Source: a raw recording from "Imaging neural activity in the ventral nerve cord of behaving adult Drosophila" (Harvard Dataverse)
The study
The authors open the dorsal thorax of adult flies and use two-photon microscopy to record nerve cord neurons and neck-connective axons while the tethered fly moves on a spherical treadmill.

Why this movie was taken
It is one whole trial of many, collected to assess Moonwalker Ascending Neurons (MANs), which project from the nerve cord to the brain and whose natural activity was unknown; it was not chosen for its content. Left: x-z cross-section of the neck connective in a MAN>GCaMP6s; tdTomato female. Cyan is GCaMP6s (calcium), red is tdTomato (activity-independent), white is both. The line labels a dorsal and a ventral pair, but spots are not individually identified; left/right is unrecorded. Horizontal scale 0.104 µm/px; vertical is depth, scale unknown. Shifts or changes shared by both colours suggest tissue motion, which is not corrected. Right: infrared side view; computed yellow marks pixels that moved during each frame. 300 frames, 0.821 s apart, 0-245.4 s; each averages two scans, so steps and walking direction are not resolved. The flow sensor shows no air puff.

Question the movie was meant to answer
Does calcium in MAN axons change during spontaneous behaviour, and if so, with which movements?

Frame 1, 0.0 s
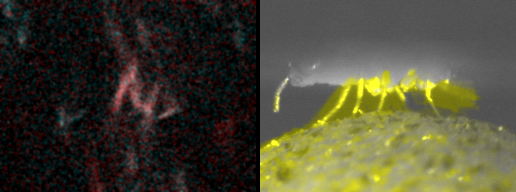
Moonwalker Ascending Neurons run from the ventral nerve cord through the neck connective to the brain, so they are placed to tell the brain what the body is doing. In other work, activating the moonwalker driver line makes flies walk backward; what these ascending cells do naturally is the open question. When an axon fires, calcium enters through voltage-gated channels and GCaMP6s brightens within a fraction of a second, then fades over a second or more. Co-expressed tdTomato ignores calcium, so a rise in GCaMP6s relative to tdTomato reports activity, while shared changes suggest movement. The trial asks whether such rises accompany particular spontaneous behaviours.

The fly is already active: motion is marked along several legs, over the ball surface and where legs swing clear of the ball at one end of the body, consistent with walking or vigorous leg movement, though direction cannot be told. Meanwhile the labelled axons, cut in cross-section, are dominated by tdTomato with only modest GCaMP6s, giving no sign of strong calcium elevation despite the movement, although one frame supplies no baseline. Their zigzag, smeared profile, shared by both fluorophores, probably comes from the connective shifting while the beam scanned through depth, rather than from axon shape. I cannot yet assign these profiles to the dorsal or ventral pair.

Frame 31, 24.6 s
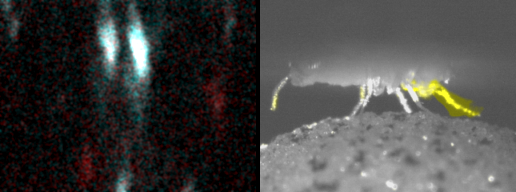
Two neighbouring Moonwalker Ascending Neuron axons have become active together, in a train of surges rather than one event. Their GCaMP6s-to-tdTomato ratio first sinks until about 3.3 s, creeps up, then jumps in both axons between 8.2 and 9.8 s and peaks near 11.5 s, roughly fivefold above the low point. Tissue motion would not readily produce such a ratio change. The joint rise suggests a shared input or coupling, and they may be one bilateral pair.

The activity does not simply follow walking. Calcium is low through the first seconds of vigorous leg and ball movement, and the jump comes as the ball briefly moves less. Calcium then falls to near balance by 15.6 s while the legs still work, and surges again at 18.9 s, just as the ball comes to rest. It decays through the stillness at 20.5 s and rises modestly during the next short bout.

At 24.6 s the ball is still while limbs at one end sweep clear of it, perhaps grooming, and both axons are very bright. Some of that brightness is shared by tdTomato and the profiles have risen in depth, so refocusing contributes; the ratio is high but below its earlier peaks, and had reached this level before the sweep. The drive may track short interruptions or stops in leg movement, or some action that goes with them.

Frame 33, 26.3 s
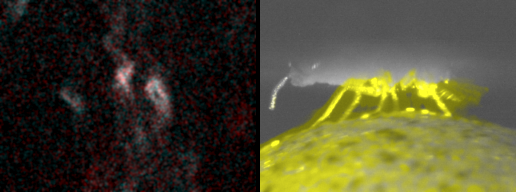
The paired Moonwalker Ascending Neuron axons are losing calcium as the fly switches from sweeping its limbs to moving its legs on the ball. The decline begins early: at 25.4 s the limbs still sweep and the ball has barely started to move, yet one axon has already shifted toward tdTomato and its neighbour has lost its GCaMP6s-rich margin, though its saturated core hides the true ratio. By 26.3 s legs and ball move vigorously and both axons are slightly tdTomato-weighted, about halfway back to their earliest low. A steady fall of this kind fits GCaMP6s decay after firing drops, so the drive probably waned before movement onset.

The simultaneous dimming of both fluorophores, the bent profiles and the extra profile appearing beside the pair are better explained by the connective shifting as the body moves. Because the calcium falls while the sweep continues, the sweep is unlikely to have been driving it; what remains at 25 s is probably left over from the earlier surges.

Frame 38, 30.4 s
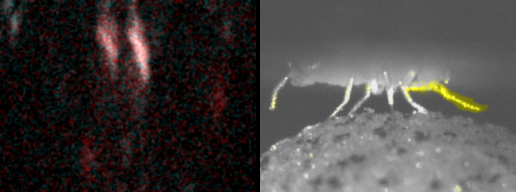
The Moonwalker Ascending Neuron axons clear their calcium through the walking bout, then take up a little together as the fly stops. From 26.3 to 28.7 s, while the legs work and the ball turns, the pair becomes more tdTomato-weighted, reaching its lowest GCaMP6s balance at 28.7 s, as expected if firing stays low and residual calcium is cleared. The ball is nearly still at 29.5 s, and within that one frame both axons regain GCaMP6s, a small rise that leaves them still on the tdTomato side of balance. At 30.4 s it has only begun to fade, at about the rate GCaMP6s decays, so it looks like a brief burst of firing rather than flicker.

The brighter profiles at 30.4 s gain both fluorophores, so that brightening probably reflects the connective settling back into focus. The doubled shapes at 28.7 and 29.5 s are probably the same two axons caught at two positions in the averaged scans.

At 30.4 s the ball is still and a limb moves clear of it, yet calcium is falling again. Stillness and free limb movement therefore do not sustain the activity; the stop itself may have triggered it.

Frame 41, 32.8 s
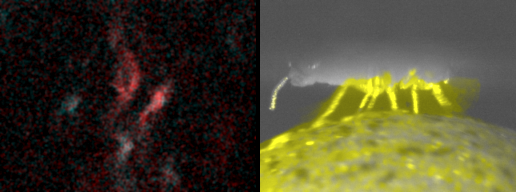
The Moonwalker Ascending Neuron pair drifts to low calcium as the fly goes from a stationary stance, moving one limb, into another vigorous bout on the ball. At 31.2 s the ball is still and the limb is still moving clear of it, now close to the body, perhaps grooming, yet both axons have become more tdTomato-weighted. So neither the pause nor this limb movement has renewed their firing, which weakens limb sweeping alone as the trigger. The pause lasted only about two seconds, so slow build-up during longer rest remains possible.

The ball and other legs begin moving by 32.0 s and are vigorous by 32.8 s, with no GCaMP6s rise. As at 25.4 s, the decline precedes ball movement and continues smoothly into it, as expected for GCaMP6s clearing after the small rise at the halt. At 32.8 s the axons drop in depth, dim and look looped or tilted, probably because the connective moves during scanning. The faint GCaMP6s-weighted spot beside them may be another neurite shifted into view; it cannot be assigned to the second pair.

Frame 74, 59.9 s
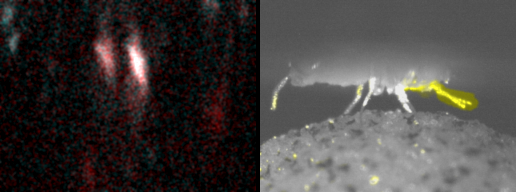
The Moonwalker Ascending Neuron pair fires in three separate surges, each shared by both axons and each followed by a decay over a few seconds. The first, after a smaller rise near 36 s, doubles the GCaMP6s balance in one frame at 38.6 s, when the ball is shifted only briefly; it fades through vigorous walking at 41.9 s and is gone by 46.0 s. The second starts at 47.6 s, peaks at 48.4 s and is partly renewed at 50.9 s, while the ball is nearly still apart from small shifts. The third comes at 55.0 s with a new walking bout, and calcium stays near balance during movement at 55.8 s, when the bent profiles probably reflect connective motion.

At 38.6 and 48.4 s the legs at the end away from the sweeping limbs lie extended on the ball, and the thin appendage hanging at that end swings. This would suit a brief push with several legs, but a snapshot cannot show force.

At 59.9 s the fly has much the same stance and limb sweep as at 50.9 s, while one axon is tdTomato-weighted and its neighbour's saturated core hides the ratio; calcium is fading from the third surge. Stance and sweep therefore do not set the activity, and neither does walking alone. The shared rises still favour common input or coupling.

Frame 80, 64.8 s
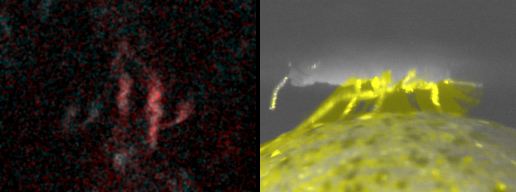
The Moonwalker Ascending Neuron pair loses calcium together while the fly still stands on a motionless ball, before the next bout begins. From 59.9 to 62.4 s both axons become steadily more tdTomato-weighted, and the neighbour's saturated core gives way to a readable, falling ratio. This slope over about three seconds fits GCaMP6s decay after firing has dropped, and refocusing would not selectively spare tdTomato.

Limbs keep sweeping until about 62.4 s, and one is lowered toward the ball by 63.2 s, so calcium falls during the sweep. A rounded part appears beneath the body from 60.7 s, perhaps the extending proboscis or folded legs, with no accompanying rise.

Vigorous leg and ball movement starts by 64.0 s, and calcium stays low. As at 25.4 s, the fall comes first, most simply because activity from the earlier surge had already ended. The bent profiles and side branch at 64.8 s probably reflect connective motion.

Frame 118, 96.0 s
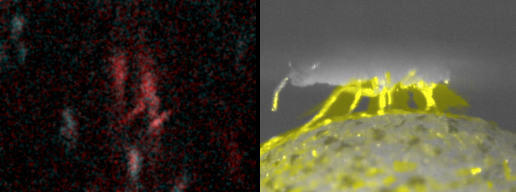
The Moonwalker Ascending Neuron pair raises calcium gradually during one long walking bout, then falls back, with only a small later rise. Both axons move from tdTomato-weighted toward balance between about 68 and 70.6 s and stay there until 74 s, while the legs work vigorously and the ball turns. By 75.5 s the balance is slipping toward tdTomato although the legs still work, and the decline continues through a complete halt at 79-80 s and into the restart at 80.4 s. Walking alone therefore does not set their activity.

At 85.4 s the ball is still and limbs at one end sweep, much as at 50.9 s, yet both axons are bright mainly in tdTomato: well in focus, with low calcium. This strengthens the case that neither stillness nor this sweep is sufficient. A small shared rise appears during vigorous movement at 88.6 s and has gone by 91.1 s, and renewed movement at 96.0 s brings none.

Fainter neighbouring profiles keep a higher GCaMP6s balance at 96.0 s, so the pair's low ratio is not a general loss of GCaMP6s detection. The drive may reflect a particular gait, direction or internal state, unresolved here.

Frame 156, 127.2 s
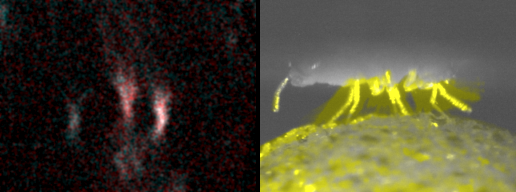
The Moonwalker Ascending Neuron pair takes up a little calcium as the fly halts at 96.8 s, sits at its lowest for about 20 seconds, then becomes active in both axons again. From 98 to 119 s the axons stay strongly tdTomato-weighted through limb sweeping on a nearly still ball (101.0 and 111.6 s), vigorous leg and ball movement (106.7 s) and almost complete rest (116.5 s). A rounded part, probably the proboscis, repeatedly extends between the front legs during this rest without any rise. Sweeping, stillness and proboscis extension are therefore each insufficient.

Movement resumes at 119.0 s, and calcium climbs one to two seconds later, over about three frames, until both axons are near balance at 122.3 s; their bent, doubled outlines probably reflect connective motion. Early in this climb the ball moves only in part and the thin appendage at the rear end swings. At 127.2 s the ratio is partly back toward tdTomato but well above that at 116.5 s, while the neighbouring profile's GCaMP6s-rich balance has changed little. This argues for real calcium entry rather than refocusing. Since the 106.7 s bout brought no rise, the drive is probably selective for some bouts or actions within them.

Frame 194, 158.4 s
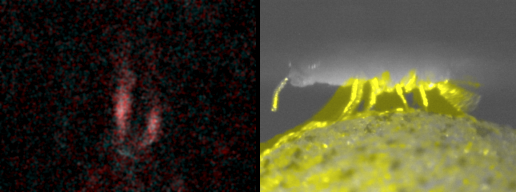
The Moonwalker Ascending Neuron pair fires two strong surges within one long walking bout. Calcium holds a little below balance from about 127 to 134 s and sinks by 141.2 s. Then, within one frame at 142.0 s, the GCaMP6s balance rises almost fourfold in both axons, peaking at 142.8 s. It fades to tdTomato-weighted by 147.7 s, and a second surge of equal size begins at 149.4 s and lasts to about 152 s. The neighbouring profile stays balanced throughout, so this is neither a shift in focus nor a general gain in GCaMP6s signal.

Both surges begin with the legs working, but just before or as they begin the ball moves in only part of the frame (142.0 and 148.6 s), as if the stride were briefly interrupted. The ball's texture is smeared into streaks at 142.8 s, suggesting fast rotation, yet calcium had already jumped a frame earlier, so fast rotation followed or at best overlapped the onset. A short braking, push or change of direction would fit; the view cannot separate them.

The doubled, near-balanced profiles at 153.5 s catch the second surge decaying. The fly stands still from about 155 to 157 s as the calcium finishes clearing, and walks again by 158.4 s with only a weak gain.

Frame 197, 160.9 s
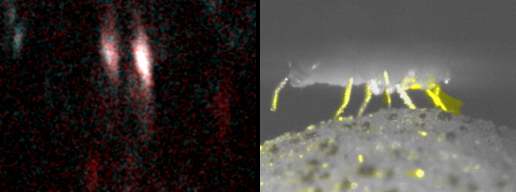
The fly stops abruptly, and the Moonwalker Ascending Neuron pair probably gains a modest amount of calcium at the halt. Both axons stay tdTomato-weighted through vigorous leg and ball movement until 160.0 s. By 160.9 s the ball is nearly still, with one limb still swinging near the end of the body, and the less bright axon has a nearly balanced ratio. Its neighbour's saturated core hides its ratio, and its rim is still rich in tdTomato. Much of the sudden brightening is shared by both fluorophores and coincides with a shift in depth, so the connective probably settled into focus; this is far weaker evidence of firing than at 142.8 s.

At 160.0 s the ball's texture is streaked, suggesting fast rotation, yet calcium is low. That weakens rotation speed alone as the trigger, unless the 160.9 s change is a delayed response. The four profiles at 160.0 s are probably the two axons caught twice, while the separate neighbouring profile remains GCaMP6s-weighted.

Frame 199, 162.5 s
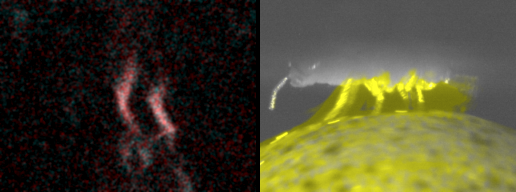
The fly resumes vigorous leg movement almost at once, and the Moonwalker Ascending Neuron pair does not build on the modest calcium gain at the halt. By 161.7 s several legs are working and the ball is starting to turn; one axon is already tdTomato-weighted while its neighbour is more mixed. By 162.5 s the ball's texture is heavily smeared, suggesting faster rotation, and both axons are tdTomato-weighted. The return toward tdTomato is small and fits either GCaMP6s decay or flicker. The larger dimming is shared by both fluorophores and, with the matching bends in the two axons, probably reflects the connective moving during scanning.

The stop I described at 160.9 s was therefore only a brief lull, and there is little sign of a delayed response to the fast rotation at 160.0 s. Fast rotation with low calcium further weakens speed alone as the trigger, although a response to this new bout could still follow. The small GCaMP6s-weighted spot beside the pair at 161.7 s is probably another neurite shifted into view.

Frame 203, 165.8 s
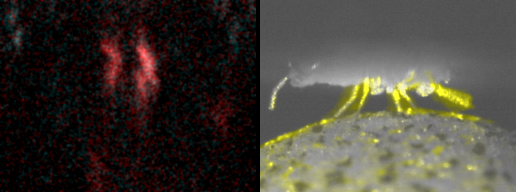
The Moonwalker Ascending Neuron pair loses its remaining calcium signal through the fast bout and stays low as the fly slows. Both axons go from a mixed, tdTomato-leaning ratio at 162.5 and 163.3 s to clearly tdTomato-weighted at 164.1 and 165.0 s. This gradual change fits GCaMP6s clearing without new firing. A neighbouring profile keeps its GCaMP6s-rich balance from 163.3 to 165.0 s, so detection has not simply failed.

The ball's texture is smeared again at 164.1 s, so the delayed response to fast rotation that I left open at 162.5 s has not appeared. The surge at 142.8 s therefore probably depended on something other than speed, such as direction, a particular leg action or internal state.

By 165.8 s the ball has nearly stopped while legs still move and one limb reaches clear of it. The axons rise in depth and one brightens mainly in tdTomato, so the connective probably shifted. Slowing has not raised calcium here, weakening the halt seen at 160.9 s as a trigger.

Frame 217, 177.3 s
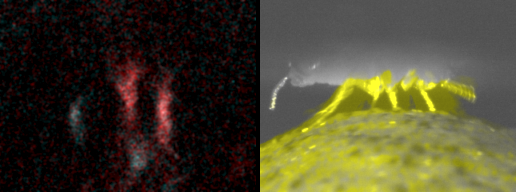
The Moonwalker Ascending Neuron pair stays at low calcium through two stops and two vigorous bouts, so the drive behind its earlier surges appears to be mostly absent. Both axons are tdTomato-weighted at 167.4 s, when the ball is still and one limb moves clear of it, and again at 173.2 s, when the fly stands almost motionless with its legs on the ball. A halt is therefore not enough to recruit them.

Leg movement does not recruit them strongly either. When walking restarts, both axons gain a little GCaMP6s by 171.5 s, about a doubling from a very low level, and it fades during the halt that follows; the next restart at 174.8 s brings a similar small gain. These may be weak firing at movement onset. The ball's texture is streaked at 175.6 s, much as at 142.8 s, yet the ratio stays low through 177.3 s.

The fainter neighbouring profiles stay GCaMP6s-rich in both rest and movement, so their balance probably reflects different reporter expression or steady calcium rather than behaviour-linked firing. The slanted axons at 169.9 s fit connective motion during scanning.

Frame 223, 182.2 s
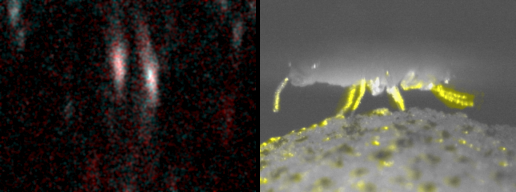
The Moonwalker Ascending Neuron pair takes up calcium as the fly halts, its clearest joint rise since about 151 s. Through vigorous leg and ball movement from 177.3 to 180.6 s, both axons stay tdTomato-weighted. By 181.4 s the ball is slowing, yet they remain low. Within the next frame the GCaMP6s balance more than doubles in both: one axon becomes GCaMP6s-rich in its core and its neighbour moves toward balance, while the ball is nearly still and a limb sweeps clear of it.

The connective has also risen in depth and straightened, so refocusing probably explains much of the shared brightening, but not the change in ratio. At this frame rate the drive could begin during the stop or just after it.

Because the halt at 173.2 s brought no rise, stopping alone is not sufficient; the type of stop, or a movement accompanying it, may matter. The gain at 160.9 s came with a similar halt.

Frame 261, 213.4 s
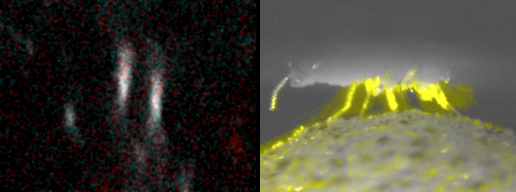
The Moonwalker Ascending Neuron pair clears its calcium after the halt, stays low through rest and vigorous movement, then becomes active in both axons again. They are strongly tdTomato-weighted by 187.1 s and remain so at 208.5 s, so the drive seen at 182.2 s was brief. At 192.9 and 197.8 s the legs and ball are almost still while a rounded part between the front legs moves up and down, probably the proboscis extending, again with no rise.

Vigorous bouts at 202.7 and 208.5 s recruit neither axon. The new surge starts as the fly stops: the ball is moving fully at 210.9 s, hardly at 211.7 s and not at all at 212.6 s, and over those frames the GCaMP6s balance rises more than threefold in both axons to its peak. At 212.6 s the thin appendage at the rear end makes a large swing while the legs there keep still. By 213.4 s the legs work again and calcium is just past its peak, with both axons near balance.

The connective has straightened and the neighbouring profile is also brighter, so focus may contribute, but it cannot explain the pair's ratio change. Stopping, or a rear-body or leg action that goes with it, fits this onset better than walking, although several earlier stops brought no rise.

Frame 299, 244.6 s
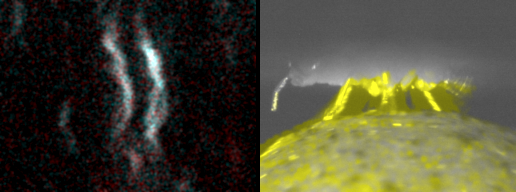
The Moonwalker Ascending Neuron pair clears its calcium, stays quiet through rest and the first walking-like bouts, then fires two strong surges in both axons near the end of the trial. Both are tdTomato-weighted by 218.3 s, so the drive at 213.4 s lasted under five seconds. A small shared rise accompanies a stop at 220 s; otherwise they are low on a motionless ball at 224.1 s and during vigorous leg and ball movement at 229.0 s.

The first surge builds from 235.5 s and peaks at 237.2 s, tripling the GCaMP6s balance while the legs keep working. By 239.7 s it is already fading, and by 241 s it has largely gone. The second jumps up at 242.9 s, peaks at 243.7 s and is still a little past balance in both axons at 244.6 s. The separate neighbouring profile neither brightens nor changes balance, which argues for calcium entry in the pair; their matching bends probably reflect connective motion.

Neither surge needs a stop, so halting is not the common trigger, although the appendage at the rear end swings at both onsets. The ball's texture is streaked at 244.6 s, but similar streaking without a rise at 162.5 and 175.6 s excludes speed alone. The pair therefore shows intermittent, shared activity, perhaps set by a particular leg action, walking direction or internal state.

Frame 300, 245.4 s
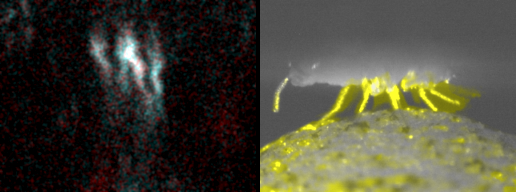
The Moonwalker Ascending Neuron pair still holds raised calcium as the recording ends, while the fly's vigorous bout seems to ease. The legs are still moving, but the ball's texture is sharper than at 244.6 s, suggesting slower rotation. One outer profile remains GCaMP6s-rich and the other roughly balanced; the central one is saturated at its core and leans toward tdTomato along its lower part. Because GCaMP6s clears over a second or more, this persistence cannot show whether firing continues.

The three main profiles are probably the two axons caught at two positions and overlapping in the middle, since the whole group has risen in depth. That would explain the brighter centre without new firing.

Across the trial, calcium in these axons does change during spontaneous behaviour, but leg movement, rotation speed, stopping or limb sweeping alone does not predict it.

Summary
Moonwalker Ascending Neurons carry signals from the nerve cord to the brain. Firing admits calcium, so GCaMP6s brightens relative to tdTomato and then fades. Here two neighbouring axons, perhaps one bilateral pair, stay at low calcium for much of the trial and fire in brief, shared surges that rise within one to three frames and decay with a time constant of about 2 s.

Surges begin near 9 s (peak 11.5 s, about fivefold above the preceding low) and come again at 18.9, 38.6, 48.4 and 55 s. A slower rise spans 68-74 s. After about 20 s at the lowest level (98-119 s), calcium climbs to balance at 122.3 s, then jumps strongly at 142.0 and 149.4 s, and again at 182.2, 212.6, 237.2 and 243.7 s; the last has not cleared when the trial ends. Smaller rises come at some halts and restarts (29.5, 96.8, 160.9, 171.5 s). Connective motion bent, doubled and refocused the axons, so ratio is better evidence than brightness.

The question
The movie answers this partly. Calcium does change: the ratio of the two axons rises and falls together through the whole trial, while a neighbouring profile in the same section keeps a steady balance.

No single coarse behaviour predicts the surges. Calcium is on average somewhat higher while the ball turns than while it is still, but vigorous walking goes with low calcium at 32.8, 106.7 and 177.3 s. Fast rotation fails at 162.5 and 175.6 s, stopping at 173.2 s, limb sweeping at 85.4 and 111.6 s, and probable proboscis extension throughout 103-118 and 192-198 s. Half of the 16 steepest one-frame rises fall where the ball moves only partly, against about a fifth of all frames: many surges begin at a stop, a small ball shift or a brief interruption of walking, though those at 55 s and near the end do not need one.

The best visible partner is movement of a thin appendage hanging at the fly's rear end, which swings in the frames where calcium rises (correlation 0.53 with the frame-to-frame change, far above time-shifted comparisons). A later trial of the same fly shows the same link (0.40). In other recordings these neurons encode pushing on the ball and backward walking most prominently, and forward walking more weakly [PMC10076225]. A push that jolts the body would fit, but 0.8 s frames and one side view cannot show force or direction.

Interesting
Shared activity. The two axons rise and fall together (frame-to-frame changes correlate at about 0.84). This could mean common input or electrical coupling; I am sure of the correlation, not its cause. Paired recordings and gap-junction knockdown in these neurons would test it.

Pushing or rear-body movement. Surges cluster with brief ball shifts, stops and swings of the rear appendage. The appendage, perhaps a wing or part of the abdomen, may only be shaken by a leg push, or its movement may itself be sensed. I am fairly sure of the association, found after looking; the trigger is a guess. Faster imaging with leg tracking, ball rotation and a fixed abdomen would separate these.

Steady neighbours. Fainter nearby profiles keep a balanced to GCaMP6s-rich ratio whether the pair is high or low. They could be the other labelled pair with steady calcium, or neurites with different reporter expression. I am sure of the difference, unsure of its meaning. Single-cell labelling and a calcium-insensitive green reporter paired with tdTomato would distinguish them.

